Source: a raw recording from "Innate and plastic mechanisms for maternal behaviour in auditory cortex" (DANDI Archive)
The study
The authors image calcium in excitatory or inhibitory neurons of the auditory cortex of female mice while playing tones, recorded pup distress calls, or calls morphed in tempo. They ask how much of the cortex's sensitivity to pup calls is innate, and how co-housing with a mother and litter, and oxytocin, shape it.

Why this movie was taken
It is a baseline recording from a pup-naive virgin C57BL/6 female, before co-housing. Pup calls with changed intervals between syllables were played; sound times are not stored. The session name includes '61f', listed among the prototypical calls (those with the most common interval). Two-photon imaging in vivo, one grey panel: excitatory neurons carry a calcium indicator (not named), and a cell brightens as calcium rises with firing. Raw rate 3.9 frames/s (about 0.26 s apart); the clip is 232 frames, 0 to 59.14 s, from raw frames 433-666 of 1220. A centred running mean of 3 frames (0.8 s) and light smoothing blur fast onsets. Contrast is fixed (gamma 0.85). Motion and bleaching are not corrected, so shifts may be tissue movement. Scale not recorded; the picture may be rotated or mirrored.

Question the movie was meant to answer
Which excitatory neurons, if any, change in brightness during the session with tempo-morphed calls in a naive female, when, and how strongly?

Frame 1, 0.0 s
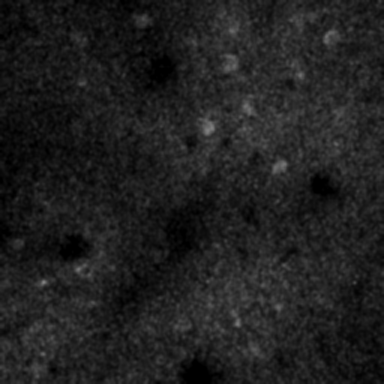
Excitatory neurons of a virgin female's auditory cortex sit here in a living mesh of dendrites, axons and blood vessels. When thalamic and cortical inputs drive such a cell to spike, voltage-gated channels admit calcium, which binds the indicator and brightens the soma. In other cortical recordings this signal rises within a few hundred milliseconds and decays over a second or so, outlasting the spikes. Superficial auditory cortex usually fires sparsely, so few cells should respond to any one sound. The experiment asks whether, before any maternal experience, some neurons respond to pup calls and how far changed syllable timing alters this; without sound times, a brightening cannot be tied to a particular call.

The network looks mostly quiet. About a dozen somata stand out modestly above diffuse neuropil, several as rings with a dim centre, as expected when the indicator is kept out of the nucleus. The brightest, a central cell, has a more filled soma and perhaps a short process; it may hold raised calcium or simply more indicator, which one frame cannot separate. Unlabelled dark patches are probably blood vessels, and the oblique dim band may be the shadow of a vessel above. Most neurons at rest would be nearly invisible here.

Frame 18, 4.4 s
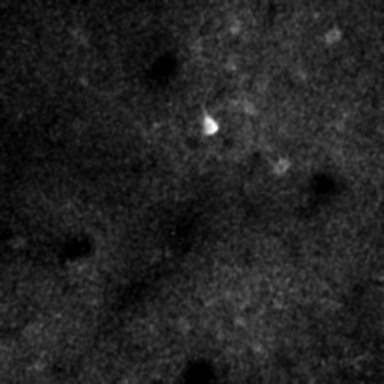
The central neuron has just fired strongly, probably a burst, since its soma goes from barely above the neuropil at 3.6 s to the brightest object in the field at 4.4 s, roughly fourfold. Calcium fills its wedge-shaped body and a tapering process, so this looks like a pyramidal cell with its dendrite lit; in other pyramidal neurons, back-propagating spikes open dendritic calcium channels. A weaker rise at 2.0 s had faded by 2.8 s, which fits a few spikes.

Two other neurons had fired earlier. A ring-shaped neuron beside the left-hand vessel roughly trebled by 0.5 s, and a soma above the upper vessel doubled at the same moment; both then decayed over the next two to three seconds, as calcium clearance would produce. Their matched timing allows a shared input, though one coincidence cannot show it, and the central cell did not join.

During the central cell's own surge nearby somata change only slightly, so a small plane shift may accompany it but cannot explain so large a rise in one cell. Whether a call drove any of these cells, or the firing was spontaneous, remains open.

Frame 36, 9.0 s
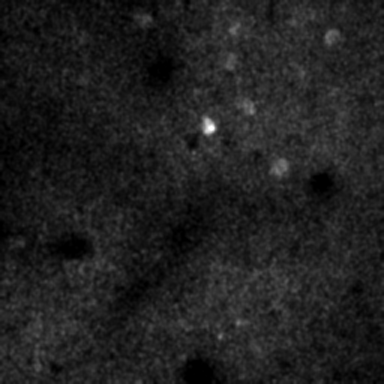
The central pyramidal-like neuron kept firing in bouts rather than giving one burst and falling silent. Its soma peaked at 4.6-4.9 s, dimmed to a low near 6.4 s, rose again to a second and higher peak at 7.2 s, then declined through 9.0 s without returning to its 3.6 s level. A rebound cannot come from decay of the first transient, so new spikes probably admitted more calcium before the earlier load was cleared. Its process was lit around both peaks and faded between and after them, as expected if spikes invade the dendrite.

Weak activity appears elsewhere. The soma up and right of the central cell rises modestly near 6.4 s, and the soma above the upper vessel, which was bright in the first second, brightens faintly again near 8.7 s, so it may have fired a few spikes. Slight tissue movement complicates such small changes: the ring-shaped soma to the lower right looks fuller from about 7 s, and the lost process at 9.0 s may partly reflect a changed focal plane. Strong activity remains confined to one cell. The two peaks are about 2.4 s apart, which could follow repeated sounds or be spontaneous bursting.

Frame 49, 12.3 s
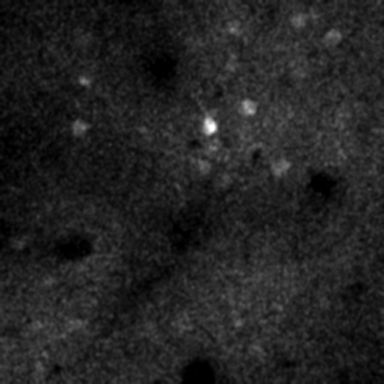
The excitatory network has become more active, with several neurons firing at staggered times. The central pyramidal-like cell cleared calcium until about 9.7-10.0 s, when its soma faded to a ring around a dim nucleus. It then refilled, reached a broad peak near 11.3 s and eased slightly by 12.3 s, so it probably fired a third bout. Its peaks at about 4.8, 7.2 and 11.3 s are unevenly spaced, by 2.4 and then 4.1 s, so they give no sign of a regular drive.

The larger of two adjacent somata near the upper right edge rose sharply to a peak at 10.2 s and was mostly cleared by 11.3 s. A small, compact one left of the upper vessel peaked at 10.8 s, then decayed. Their different timing favours separate firing over a shared focus shift.

At 12.3 s the ring-shaped neighbour up and right of the central cell and a left-hand soma below the compact one brighten together, possibly through a shared input, though tissue movement could contribute. The central cell's process shows best after its somatic peak, so its visibility probably depends partly on focal plane.

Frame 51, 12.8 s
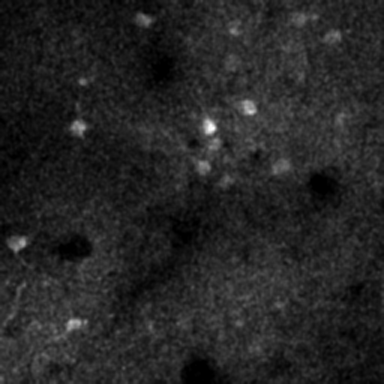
Several excitatory neurons now brighten almost together, probably because a shared input or brief network event makes them spike. The ring-shaped neighbour and left-hand soma, already rising at 12.3 s, keep filling. A wedge-shaped cell beside the left-hand vessel, a lower-left soma, a soma near the upper vessel and one below the central cell all climb through 12.5 s to 12.8 s. Frame averaging blurs their order, so the two early cells need not have led.

The central cell eases slightly, and the compact soma left of the upper vessel fades, so not every cell joins. The wedge-shaped cell shows a thin process, and a separate neurite lights up below it, consistent with calcium entering dendrites. Tissue movement could instead bring these fine processes into focus, and the field has shifted slightly. Still, somata farther right stay nearly steady and the neuropil shows no general rise, favouring selective firing, perhaps mixed with movement. A call is a plausible trigger, but remains unproven.

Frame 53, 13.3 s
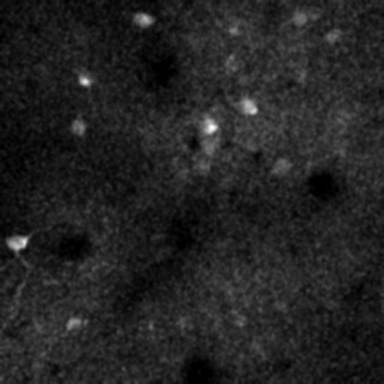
The synchronous event is breaking up into different time courses. The wedge-shaped cell beside the left-hand vessel keeps gaining calcium signal through 13.3 s. Its lower process now bends and runs on into the neurite I called separate, so that neurite probably belongs to this cell. A second process emerges from its vessel-facing corner, giving it several visible neurites. The soma above the upper vessel and the neighbour up and right of the central cell also strengthen, while the compact soma left of the upper vessel stays dim until 13.1 s and then jumps at 13.3 s, consistent with a new burst after its 10.8 s peak.

The left-hand soma, the lower-left soma and the one below the central cell fade, while the central cell dims unevenly. Calcium clearance may contribute, but the left-hand vessel also loses its crisp outline, so a focus shift probably explains part of these opposing changes and the newly visible neurites. That weakens the case for a purely shared input; the compact cell's abrupt rise still looks most like firing.

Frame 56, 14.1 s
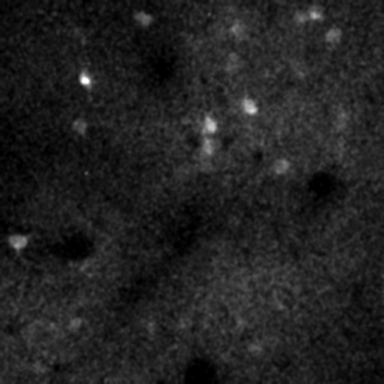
The synchronous event is ending in most of the cells that joined it, while three neurons carry on with bursts of their own. The compact neuron left of the upper vessel climbs from 13.3 s to become the brightest in the field by 13.6-13.8 s, a short process shows below it, and it remains bright at 14.1 s. The neighbour up and right of the central cell rises again to its own peak at 13.6 s, and the soma directly below the central cell peaks at 13.8 s before starting to fade. Most other cells are dimming, so a loss of focus across the field cannot explain these rises, which strengthens the case for real firing, although a plane shift may have helped bring the lower soma into view.

The wedge-shaped cell loses its long neurite by 13.8 s while its soma dims more gradually. In other neurons, thin dendrites clear calcium faster than the soma because they have more membrane per volume, but tissue movement could also carry the neurite out of focus. The soma above the upper vessel and the lower-left soma fade as well.

The central cell slowly declines, and a small soma near the upper right appears by 14.1 s, perhaps firing weakly.

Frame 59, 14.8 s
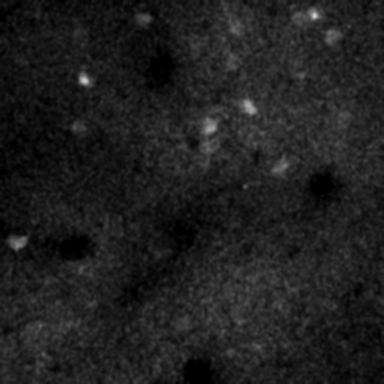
The local burst of activity is winding down, and most neurons are now clearing calcium rather than admitting more. The compact neuron left of the upper vessel is still bright at 14.3 s and dims steadily through 14.8 s. This gradual fall after a fast rise is what calcium extrusion and indicator unbinding would produce once spiking stops or slows. The central cell and the neighbour up and right of it decline too.

The small upper-right soma goes the other way at first, brightening to a peak at 14.3-14.6 s and easing by 14.8 s, so it probably fired briefly while its neighbours recovered.

The soma directly below the central cell, bright a second earlier, fades to a faint ring around a dim nucleus in the same place. That is how a neuron returning to rest looks when the indicator is kept out of the nucleus, and the central cell took the same form near 10.0 s, so its earlier brightening was probably real firing at least in part. Slight tissue movement still limits the reading: the soma to the lower right of the central cell turns from a ring into an oblique shape.

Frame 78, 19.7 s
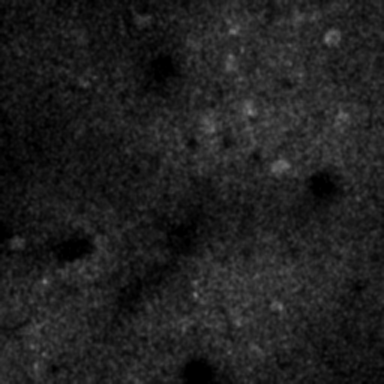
The network falls back to a quiet state over these five seconds, as spiking mostly stops and neurons clear calcium. The compact cell left of the upper vessel is nearly gone by 16.4 s, while the central and wedge-shaped cells fade more slowly, until about 18.2 s. Vessels stay recognisable, so loss of focus is unlikely to explain the whole decline.

Three brief events interrupt it. At 15.6 s the larger neuron beside the small upper-right soma peaks after that soma has dimmed, then decays through 17.4 s, so the neighbours probably fired in succession. Around 15.6-15.9 s a branched arbor with a thicker, soma-like centre lights up near the lower left and has largely faded by 16.4 s. It is probably one neuron's dendrites filling with calcium during spikes or local dendritic activation; the rest of the field is steady then, so a plane shift is a poorer explanation. Near 18.2 s the soma above the upper vessel rises weakly and decays.

The central cell shows no further strong bout. Cells still visible at 19.7 s, such as the upper-right ring, probably show mainly resting indicator.

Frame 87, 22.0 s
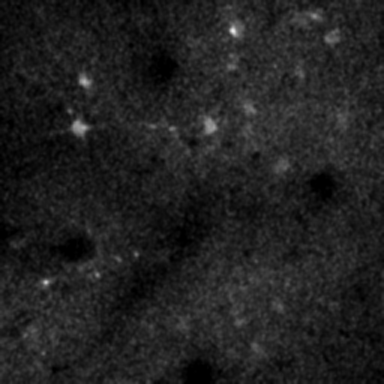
The excitatory network leaves its quiet state in steps. A small spot near the left-hand vessel lights up first, from 19.7 s to a peak at 20.2 s, probably calcium in an axonal or dendritic segment. The central cell follows: it is faint at 20.0 s, clearly filled by 20.5 s and brightest near 20.7 s, then loses most of its gain by 21.5 s, so this was probably a short burst. From 21.5 s the compact neuron left of the upper vessel and a star-shaped neuron below it, the left-hand soma that fired near 12.8 s, rise together, and by 22.0 s both are bright along with an upper-edge soma right of the upper vessel. Vessel outlines change little while other somata barely change, so selective spiking explains this better than movement.

By 22.0 s the star-shaped cell shows short processes, and a thin beaded neurite lies between it and the central cell. It may belong to the star-shaped cell, since it brightens at the same time, but it does not demonstrate a connection. The spot by the left-hand vessel brightens again, now with a row of beads, perhaps one active axon or dendrite. The later group may share an input; a call remains possible.

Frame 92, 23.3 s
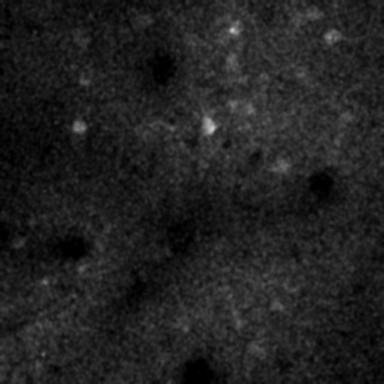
The second group of neurons has stopped firing strongly and is clearing calcium, while the central cell loads again. The compact neuron left of the upper vessel fades quickly, nearly gone by 22.8 s. The star-shaped neuron dims more slowly and loses its short processes by about 22.5 s, leaving a rounded soma still visible at 23.3 s. Starting together but decaying differently suggests unequal calcium loads or some continued spiking. The upper-edge soma right of the upper vessel peaks at 22.3 s and then declines gradually, and the beaded segments beside the left-hand vessel fall to about half by 22.8 s.

The central cell instead rises modestly from about 22.5 s to 23.3 s, brightest along one edge, so it probably fired a few more spikes. Slight tissue movement may contribute, since vessel outlines change from 22.8 s and a faint apical process appears at 23.0 s.

At 23.3 s a thin, wavy process appears where the beaded neurite had faded, although the star-shaped cell keeps dimming. That weakens my assignment of the neurite to that cell; a focus shift or another neuron's process could explain it.

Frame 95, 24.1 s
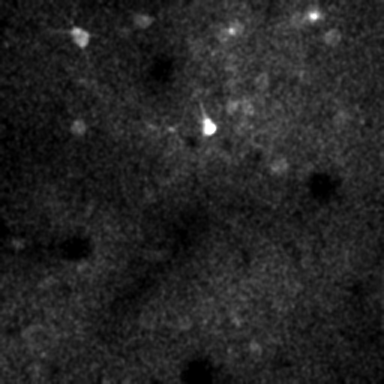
The central pyramidal-like neuron now fires a strong burst on top of calcium it had not yet cleared. Its soma gains a little by 23.6 s, more at 23.8 s, and is bright enough at 24.1 s to saturate the display, so the peak cannot be measured. Its tapering process lights up at the same time, probably a dendrite filling with calcium as spikes invade it.

It is not alone. A neuron up and to the left of the upper vessel brightens by 23.6 s and shows a thin process by 24.1 s, while a compact soma beside the upper-right ring rises from 23.8 s, about fourfold by 24.1 s. These staggered onsets, although blurred by averaging, could come from shared input reaching the cells unequally or from separate firing.

The focal plane shifts clearly in this interval, and a faint soma up and right of the central cell appears with the shift rather than with any burst. Movement may therefore add to the newly visible processes and the upper-left neuron, but it cannot explain the central and compact somatic rises. The wavy process breaks into spots that brighten from 23.0 s, before the central cell's main rise, so they may be entering focus; their ownership remains unclear.

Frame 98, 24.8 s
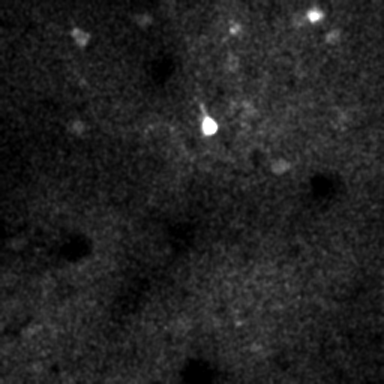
The central pyramidal-like neuron is still holding a very high calcium load, and its burst probably continued past 24.1 s. The saturated part of its soma widens through 24.3 s and stays broad to 24.8 s, so calcium is probably still entering about as fast as it is cleared, although clipping would hide a modest decline. The base of its dendrite stays lit and looks thicker.

The compact upper-right soma also keeps gaining signal, while the neuron up and left of the upper vessel loses its thin process by 24.6 s and dims. Cells active together moments ago have therefore diverged, so any shared input did not produce equal, lasting firing.

The spots near the central cell persist to 24.6 s, then fade while its soma stays saturated. This weakens the idea that they belong to it, but does not exclude it: the lower-right soma becomes oblique and vessel outlines shift, so a small plane change probably contributes.

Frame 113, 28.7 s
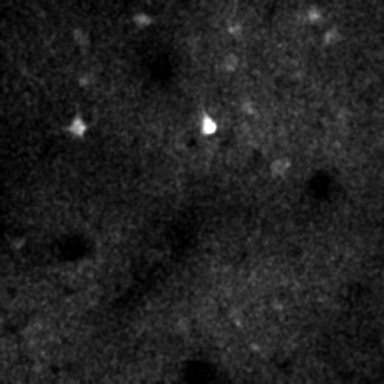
The central pyramidal-like neuron stays heavily loaded with calcium for nearly four more seconds. Its saturated area shrinks by about half to 27.4 s, widens again by 27.9 s and is still large at 28.7 s, so it probably kept spiking, with a fresh burst near 27.6 s. Its dendrite shortens by 26.1 s and partly reappears by 28.2 s, with the refilling, while small dark vessel profiles emerge below the soma, so spike invasion and a plane change may both contribute.

Other neurons fire at staggered times. The neuron up and left of the upper vessel rises to a second peak at 25.6 s before clearing, so it too fired again. The compact neuron left of the upper vessel peaks at 25.9 s and decays. The soma above the upper vessel peaks at 26.6 s and fades slowly, while the star-shaped neuron rises modestly at the same time, dips, then fires more strongly by 28.7 s, with short processes lit. The compact and star-shaped cells fired together near 22.0 s but separately now, and the upper-edge soma that accompanied them then stays low, so their partnership is loose. The compact upper-right soma mostly clears calcium.

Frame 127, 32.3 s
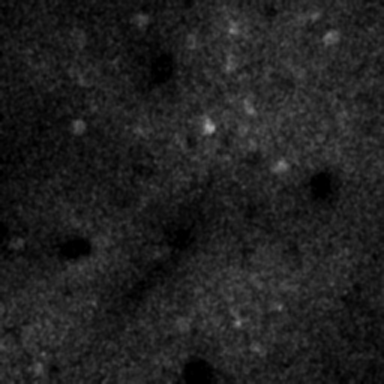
The network is returning to quiet, with its two most heavily loaded neurons now clearing calcium. The star-shaped neuron dims from 28.7 s without a rebound. Its short processes go by about 30.5 s, leaving a faint, rounded soma at 32.3 s. Its fall, with a time constant near 2.8 s, is slower than the compact cell's earlier one, so a few spikes may have continued as it declined.

The central pyramidal-like neuron follows later. It stays clipped through 30.2 s while its dendrite shortens, then drops steadily from 30.5 s to a modest, uneven soma, with a time constant of only about 1.2 s. Clearing this fast, it would hardly have stayed saturated for six seconds on slow clearance alone, which strengthens the case that it kept spiking for much of that time. Pumps and exchangers probably remove the calcium once firing slows.

The soma above the upper vessel and the compact upper-right and compact left somata also fade, and no new strong burst appears. Vessel outlines sharpen by 32.3 s, so a small plane shift may add to the uneven soma and lost dendrite, but it cannot readily explain the gradual, cell-by-cell declines.

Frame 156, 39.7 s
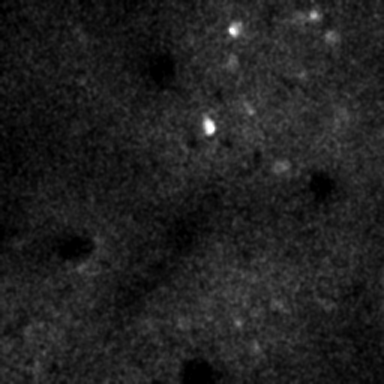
The network falls quiet, then becomes active again with a partly different set of neurons. The central pyramidal-like neuron clears calcium to a faint ring by 33.5 s and stays near there until 35.3 s, so its long, high load left no lasting elevation. It then fires twice: its soma is bright by 35.8 s, lower at 37.1 s, and saturated from 38.4 s to a peak near 39 s, easing by 39.7 s. The second rise needs new spikes, and probably more of them.

Before it fires, faint spots reappear beside it from about 34.3 s while its soma is still at rest. A plane shift at that time may help reveal them, but they are unlikely to report this cell's spikes.

By 38.4 s two other neurons have joined: the upper-edge soma to the right of the upper vessel and the compact soma beside the upper-right ring. The compact one decays steadily through 39.7 s, whereas the upper-edge soma dips at 38.9 s and rises again by 39.7 s, so they may share an input but not its duration. The star-shaped and compact left neurons stay silent, so recruitment varies between episodes.

The central dendrite shows as a long, thin process near 36 s but only as a stub during the stronger burst, so focal plane probably governs its visibility more than spike strength does.

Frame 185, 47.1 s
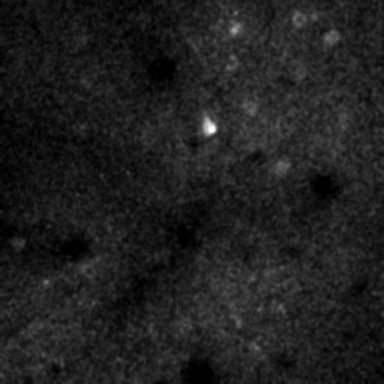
The central pyramidal-like neuron ends its long bout, clears much of its calcium, then fires again. Its soma dips near 41.2 s, refills by 42.0 s, probably with fresh spikes, falls to a modest glow by 46.1 s, and a strong new rise to 46.8 s requires fresh calcium entry. Small vessel profiles below it change by then, so a plane shift may shape the uneven soma, but hardly the whole rise.

The spots beside it light up strongly at 40.7-41.7 s, just as its soma dips and while the rest of the field is steady, so they probably belong to another neuron's neurite.

Two other neurons fire briefly in between. By 42.0 s the wedge-shaped cell beside the left-hand vessel and the soma above the upper vessel are both bright, together with the central cell's refilling; they decay over the next few seconds, so they may share an input. Both had also joined the event near 13 s. The wedge-shaped cell's long lower neurite reappears with its soma, strengthening the case that it belongs to this cell, and is lost by 43.5 s while the soma still glows, consistent with faster dendritic clearance.

The upper-edge soma right of the upper vessel stays raised and climbs again from 42.5 s, fading only after about 44.5 s, so it also kept firing.

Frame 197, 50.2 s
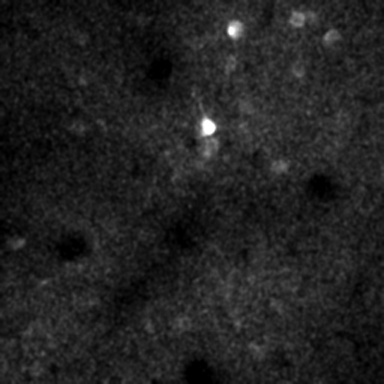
The central pyramidal-like neuron fires two more bouts, the second alongside other cells. Its soma fills to a peak near 48.1-48.6 s and partly clears calcium by 49.4 s. By 50.2 s it is saturated, a rapid jump that needs a fresh, probably stronger burst. Its long, thin dendrite reappears with this jump, so calcium entering during back-propagating spikes may contribute, although focal plane has governed its visibility before.

The upper-edge soma right of the upper vessel, low until 49.4 s, more than trebles by 50.2 s. The larger of the two adjacent upper-right somata doubles over the same interval, and the ring-shaped neuron just below the central cell lights up with its nucleus still dim. A shared input to these cells is plausible, perhaps a call. The ring is the weakest case, because the focal plane changes at the same time and nearby small vessel profiles change with it, so the cell could partly have moved into focus; the modest upper-right rise carries the same doubt. The compact neuron left of the upper vessel brightens only faintly near 48.6-48.9 s, so it is not part of this event.

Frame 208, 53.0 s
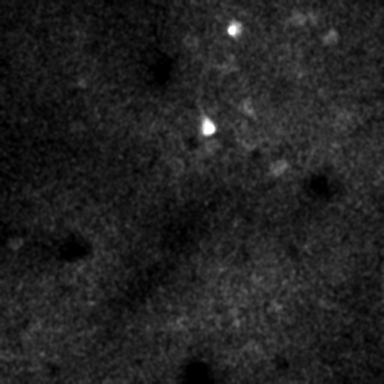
The central pyramidal-like neuron and the upper-edge soma right of the upper vessel keep a high calcium load for nearly three seconds, while the ring-shaped cell drops out. The central cell's saturated area grows to 50.7 s, shrinks gradually to 52.5 s, so it was probably starting to clear calcium, then widens again by 53.0 s, consistent with a few fresh spikes. The upper-edge soma fills further to a peak near 51.5 s and narrows only moderately by 53.0 s, so it too probably kept firing, although clipping hides its peak.

The larger of the two adjacent upper-right somata fires again, peaking at 51.5 s and mostly clearing by 53.0 s. It rises as the upper-edge soma is still filling, so those two may share input, but it lasts far less long.

The ring-shaped neuron below the central cell fades by 51.2 s, just as the long dendrite shortens and small dark vessel profiles emerge nearby. A small plane shift probably explains much of this, so my case that the ring-shaped neuron shared the 50.2 s input is weaker. The faint soma and thin processes appearing right of the central cell may likewise be entering focus.

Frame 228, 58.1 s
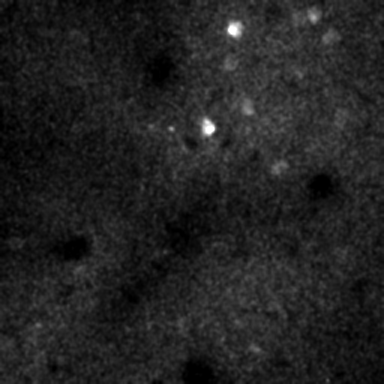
The central pyramidal-like neuron keeps a high calcium load through repeated bouts rather than one steady one. Its soma dips near 54.5 s, fills out again to a peak at 56.3 s, probably with fresh spikes, and by 58.1 s is smaller and uneven. The upper-edge soma behaves differently: it clears to little more than half its peak signal by 56.6-56.8 s, while the central cell is high, then refills to 58.1 s, which needs a new burst. Their loads therefore overlap without rising and falling together.

Two adjacent upper-right neurons fire in succession: the larger brightens by 54.8 s, then its compact neighbour takes over, peaking near 56.1-56.3 s and decaying. Near 15.6 s the order was the reverse, compact first, so a fixed chain between them is unlikely; they may share an input.

The soma up and right of the central cell rises briefly at 53.8 s and again at 58.1 s. The spots beyond the central cell reappear by 57.6 s as that cell dims and the star-shaped neuron stays silent, making either owner less likely. The plane shifts mainly after this, so it may add to the lost dendrite, the uneven central soma and the second up-right rise, but hardly starts the spots.

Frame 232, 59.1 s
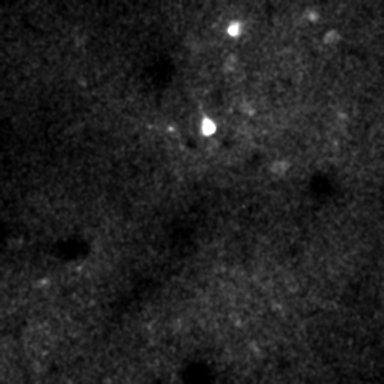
The central pyramidal-like neuron had not finished its bout: it fires again before clearing the calcium left at 58.1 s. Its uneven soma fills a little by 58.6 s, then saturates broadly by 58.9-59.1 s, and the dendrite reappears as it does so. This probably reflects fresh spikes invading the dendrite, although a plane shift may contribute, since the left-hand vessel's outline changes too. The small dark profiles below the soma persist, so focus alone is a poor explanation for the refilling.

The upper-edge soma stays bright, probably still firing, while the soma up and right of the central cell fades. The spots strengthen together with the central burst, but they had already lit up while this cell was dimming and, near 41 s, during one of its dips. The coincidence is therefore weak evidence of ownership, and another neuron's neurite remains the likelier source.

Across the clip, the central cell fires most often and most strongly and others join briefly in changing combinations, so activity is sparse. Without sound times, none of it can be assigned to a pup call or a particular tempo.

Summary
Excitatory neurons in the auditory cortex integrate synaptic input and spike. Calcium enters with the spikes, brightening the indicator, and is then cleared over seconds. Over this minute the network was sparse and episodic, as in awake rat auditory cortex, where sounds strongly drive under 5% of neurons at any instant (PMC2214813).

One central, probably pyramidal neuron dominated. It fired bouts peaking near 4.8, 7.2 and 11.3 s with no regular rhythm, returned briefly at 20.7 s, then stayed saturated from 24.1 to about 30 s. It cleared by 33.5 s and fired repeatedly from 35.6 s to the end.

Other cells joined in changing combinations. Two fired together at 0.5 s. Several brightened at 12.5-13.3 s, including the wedge-shaped cell with its long neurite; the compact left neuron and two neighbours of the central cell peaked at 13.6-13.8 s. The compact left, star-shaped and an upper-edge soma rose together by 22.0 s. The wedge-shaped cell and the soma above the upper vessel fired together again near 42 s. The upper-edge soma was active from 37.9 to about 45 s and from 49.9 s to the end. Quiet intervals near 19.7 and 33.5 s separated these episodes. Plane shifts, clearest near 24, 34 and 58 s, probably explain some faint rings and processes.

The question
The movie answers this partly. It shows which neurons brightened and when, but not whether calls or their tempo caused it, because sound times are missing. The central neuron changed most, from a soft glow at 0.0 and 20.0 s to saturation near 24.8, 39 and 59.1 s. The upper-edge soma right of the upper vessel came next in duration, highest near 51.5 s and at the end. The compact upper-right soma reached a similar brightness but briefly, near 14.6, 24.6, 38 and 56 s. The wedge-shaped, compact left and star-shaped neurons, among others, fired briefly. Many visible somata changed little. Strength can only be ranked roughly, since clipping hides peaks and movement is uncorrected. Nothing here separates call-evoked from spontaneous firing.

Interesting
1. The central neuron holds saturating loads for six seconds or more, yet clears with a time constant near 1.2 s after 30 s. This suggests sustained spiking, perhaps from recurrent drive, high excitability or sound trains. In a second baseline recording of the same field it again stays loaded for many seconds, so this may be a stable trait. I am moderately confident; very high indicator expression could exaggerate it. Cell-attached recording with imaging, in silence and during calls, would test it.

2. The upper-edge soma is active with the central neuron at 38.4 s and from 50.2 s, but not in its early bouts, and it nearly halves at 56.6 s while the central cell is high. In the second recording the two overlap only loosely. They may share some input, perhaps varying with brain state. Confidence is low. Correlating all 1220 frames with sound times, pupil size and locomotion would test it, and paired recording would test a connection.

3. Spots beside the central neuron brighten together, so they probably lie on one neurite. They strengthen with its bursts at 24.1 and 59.1 s, but also light up near 41 s and 57.6 s as it dips or dims, so another cell is the likelier owner. Confidence is moderate; volumetric imaging with sparse labelling would settle it.

